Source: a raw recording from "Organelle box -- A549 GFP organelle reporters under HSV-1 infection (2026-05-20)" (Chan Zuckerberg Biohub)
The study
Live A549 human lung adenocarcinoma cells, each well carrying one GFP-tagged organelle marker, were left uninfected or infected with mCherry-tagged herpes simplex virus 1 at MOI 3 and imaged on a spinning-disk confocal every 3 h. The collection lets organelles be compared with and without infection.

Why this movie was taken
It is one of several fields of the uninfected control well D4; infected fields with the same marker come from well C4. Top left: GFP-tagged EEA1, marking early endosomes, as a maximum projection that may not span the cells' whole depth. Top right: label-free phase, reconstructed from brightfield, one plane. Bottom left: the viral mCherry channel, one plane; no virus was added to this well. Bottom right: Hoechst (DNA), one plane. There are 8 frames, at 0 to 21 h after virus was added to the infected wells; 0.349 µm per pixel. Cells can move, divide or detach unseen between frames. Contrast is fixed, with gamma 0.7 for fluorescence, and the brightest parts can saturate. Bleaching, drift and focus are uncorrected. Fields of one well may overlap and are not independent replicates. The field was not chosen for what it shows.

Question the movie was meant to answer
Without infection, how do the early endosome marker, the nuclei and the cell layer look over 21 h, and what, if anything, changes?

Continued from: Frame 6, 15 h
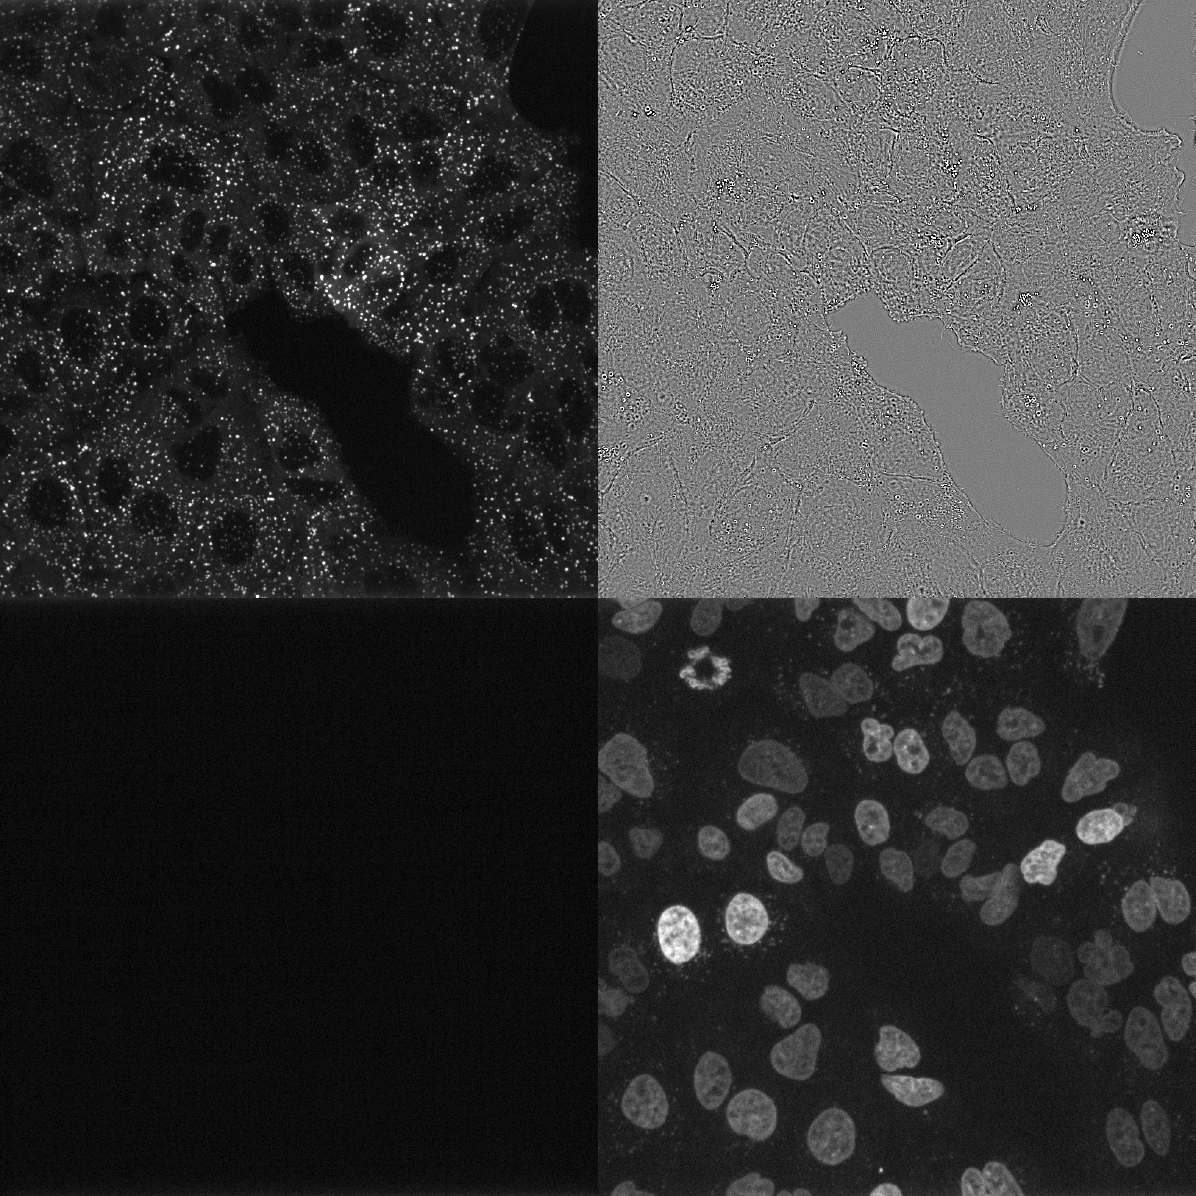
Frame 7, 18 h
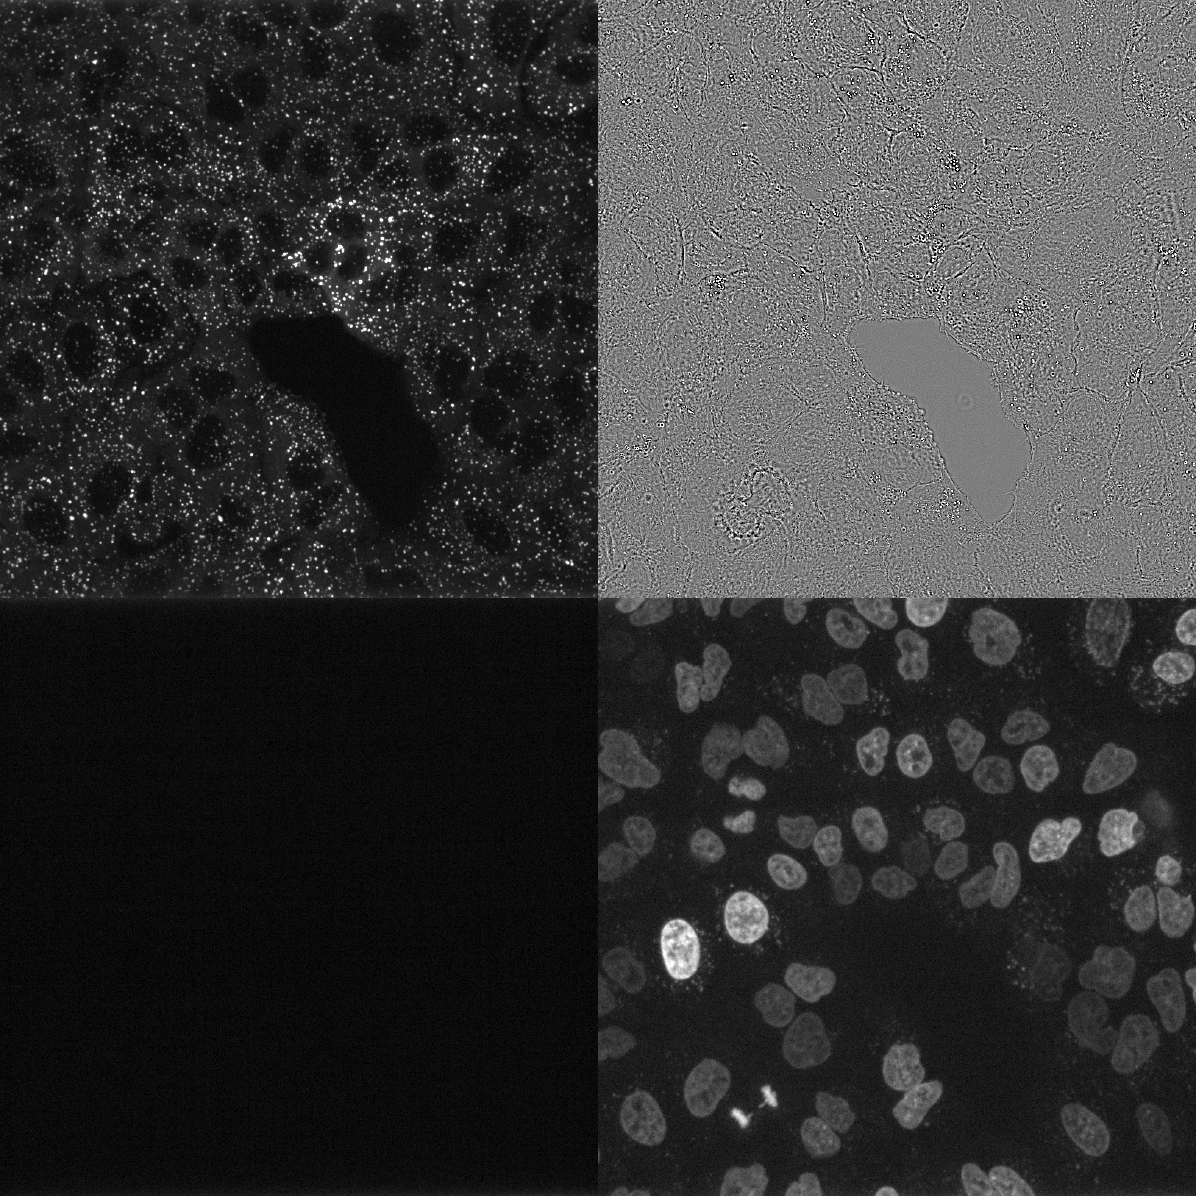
The sheet is sealing while it keeps dividing. Cells now cover the cell-free area at the upper right, with EEA1 puncta and bright nuclei where there were none, and a thin EEA1-poor seam separates them from the cells already there. A neighbouring front therefore probably moved in from outside the field and met this one. The central gap has shrunk by about a fifth as its border advanced.

The chromosome ring has become two daughter nuclei, and three other single nuclei, two near the left of the bridge and one low in the sheet, have apparently become pairs. Lower left, an interphase nucleus is now in anaphase in a rounded cell. A DNA fragment between its two chromosome masses suggests a lagging chromosome or bridge, a possible source of micronuclei. EEA1 puncta stay crowded around both masses, so this anaphase cell shows none of the dimming seen around the ring. Daughters at the gap's edge have rounder, smoother nuclei, as expected during re-entry into interphase.

Elsewhere EEA1 stays punctate, with the bridge cluster now gathered around and between nuclei. The viral channel remains empty.

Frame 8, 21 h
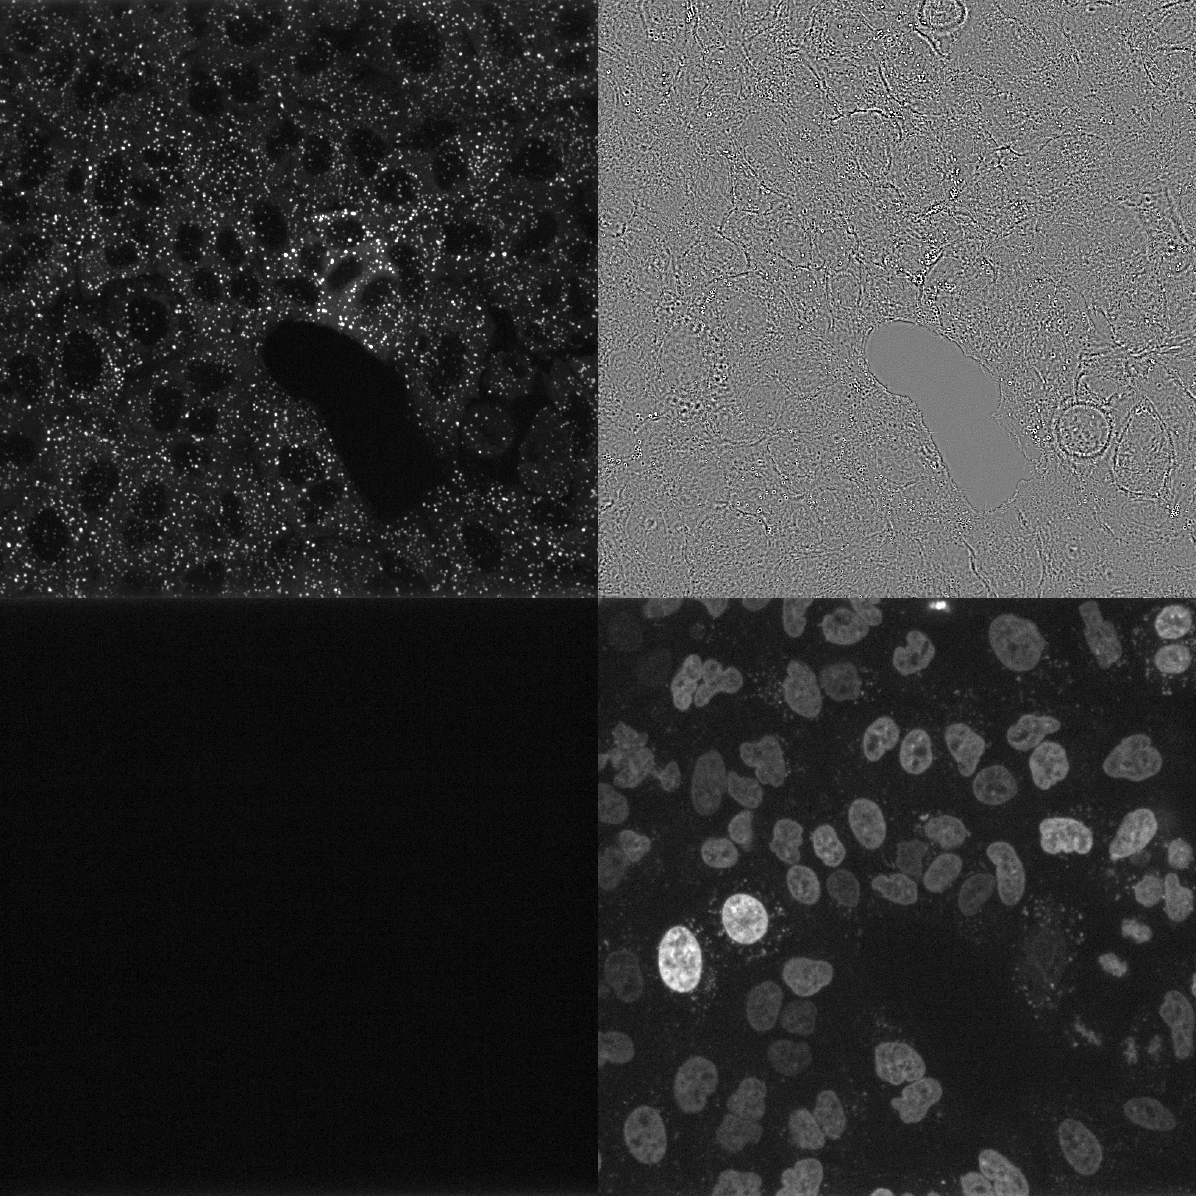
Three neighbours right of the gap have entered or passed through mitosis almost together. Large nuclei there have given way to a metaphase plate in a rounded cell, a paired anaphase or telophase figure, and two small, crumpled daughter nuclei. These cells have drawn in, leaving EEA1-poor spaces between them. Puncta are sparser in the metaphase cell and dimmer in the anaphase cell than nearby, while their haze is no higher. Rounding that takes endosomes out of the projected depth fits this at least as well as EEA1 release, which should raise the haze.

The lower-left anaphase pair has become decondensing nuclei in re-flattened cells. A nucleus left of the gap is apparently two, while one near the left edge is now a lobed cluster, possibly after faulty division; the ring cell's daughters near the top left also form a multilobed group. At the top edge, very compact DNA in a rounded cell is probably mitotic, though death is possible.

The gap narrows only modestly and remains open. In the bridge, bright EEA1 puncta persist but have moved again, now lying around and between the nuclei over a dimmer haze than at the start. Across 21 h without virus, division and spreading remodel the sheet while early endosomes stay mostly punctate; the viral channel remains empty, so infected wells must be judged against this changing baseline.

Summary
A549 cells internalise membrane and cargo, which early endosomes sort. EEA1 is known to bind Rab5 and PI3P there and tether vesicles for fusion, so its puncta mark endosomes carrying the protein, while the haze is probably the cytosolic pool. Over 21 h the sheet spread and proliferated. One enclosed hole closed by 3 h, another by 12 h, and the upper-right clear area by 18 h. The central gap made no net progress from 6 to 12 h, when rounding cells drew back from its border, then became enclosed by 15 h and was smaller but open at 21 h. Divisions appeared throughout: a late anaphase or telophase already at 0 h, another at 6 h, many new daughter pairs at 9–12 h, a metaphase plate at the free edge at 12 h with daughters by 15 h, a chromosome ring at 15 h, an anaphase at 18 h, and several mitoses right of the gap at 21 h. Rounding cells drew in and re-flattened daughters formed part of the gap's border, so division and spreading together reshaped the sheet. Endosomes stayed scattered, with a bright cluster repeatedly rearranging, but persisting, in the bridge cells.

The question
Without virus, EEA1 stays cytoplasmic and mostly punctate from 0 to 21 h. Its clearest change is local and reversible: haze rises and puncta dim in the 12 h metaphase cell, and the haze has fallen again around its daughters at 15 h. Across the sheet, puncta do not become fewer or finer: their density rises by about a tenth and their apparent size is steady, while they dim by about a tenth and the haze by about a sixth. Two other uninfected fields of this well drift the same way, so bleaching, focus or denser packing could explain it. Detected nuclei rise from roughly 45 to 80 and are often smaller, with repeated mitosis and persistent lobed or fragmented forms; Hoechst dims in undivided nuclei too. The cell-free area falls from about 15% to 4%, so the layer becomes nearly confluent. The viral channel stays empty. The movie answers the question clearly for pattern and layer, and partly for endosome number and brightness. It describes one field, without an infected comparison.

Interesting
1. Mitotic cells differ in EEA1. Puncta dim around the 15 h ring and thin out in the 21 h metaphase cell, keep near-normal density in the 9 and 12 h metaphase cells, and are crowded in the 6 and 18 h anaphases. Metaphase alone therefore does not decide it. In other human cells EEA1 endosomes stay dispersed in the mitotic cytoplasm, with less EEA1 on spindle-associated Rab5 vesicles (PMC6163544), and blocking PI3P synthesis releases EEA1 from membranes (PMC8946653). Rounding beyond the projected depth or partial PI3P loss could explain the dimming. The difference is moderately sure, its cause uncertain. Test with fast full-depth imaging alongside a PI3P probe and Rab5.

2. Hoechst brightness seems to run in lineages. A bright nucleus on the right gave descendants still about 1.5 times as bright as the gap-edge daughters at 15–21 h, and two bright neighbours left of the gap stayed brighter still and undivided for 21 h, perhaps as sisters. Inherited DNA content or dye efflux could explain this; A549 cells contain a Hoechst-excluding population with higher ABCG2 expression (PMC2234429). Moderately sure. Test with lineage tracking, an ABCG2 inhibitor and a histone reporter.

3. Probable chromosome missegregation recurs: fragments beside dividing DNA at 9 and 18 h, small bodies at 12 h, and multilobed nuclei after the ring's division at 21 h. It could reflect tumour instability or stress from Hoechst and light. Moderately sure. Test by imaging histone-tagged cells without Hoechst at lower light dose, with centromere staining.

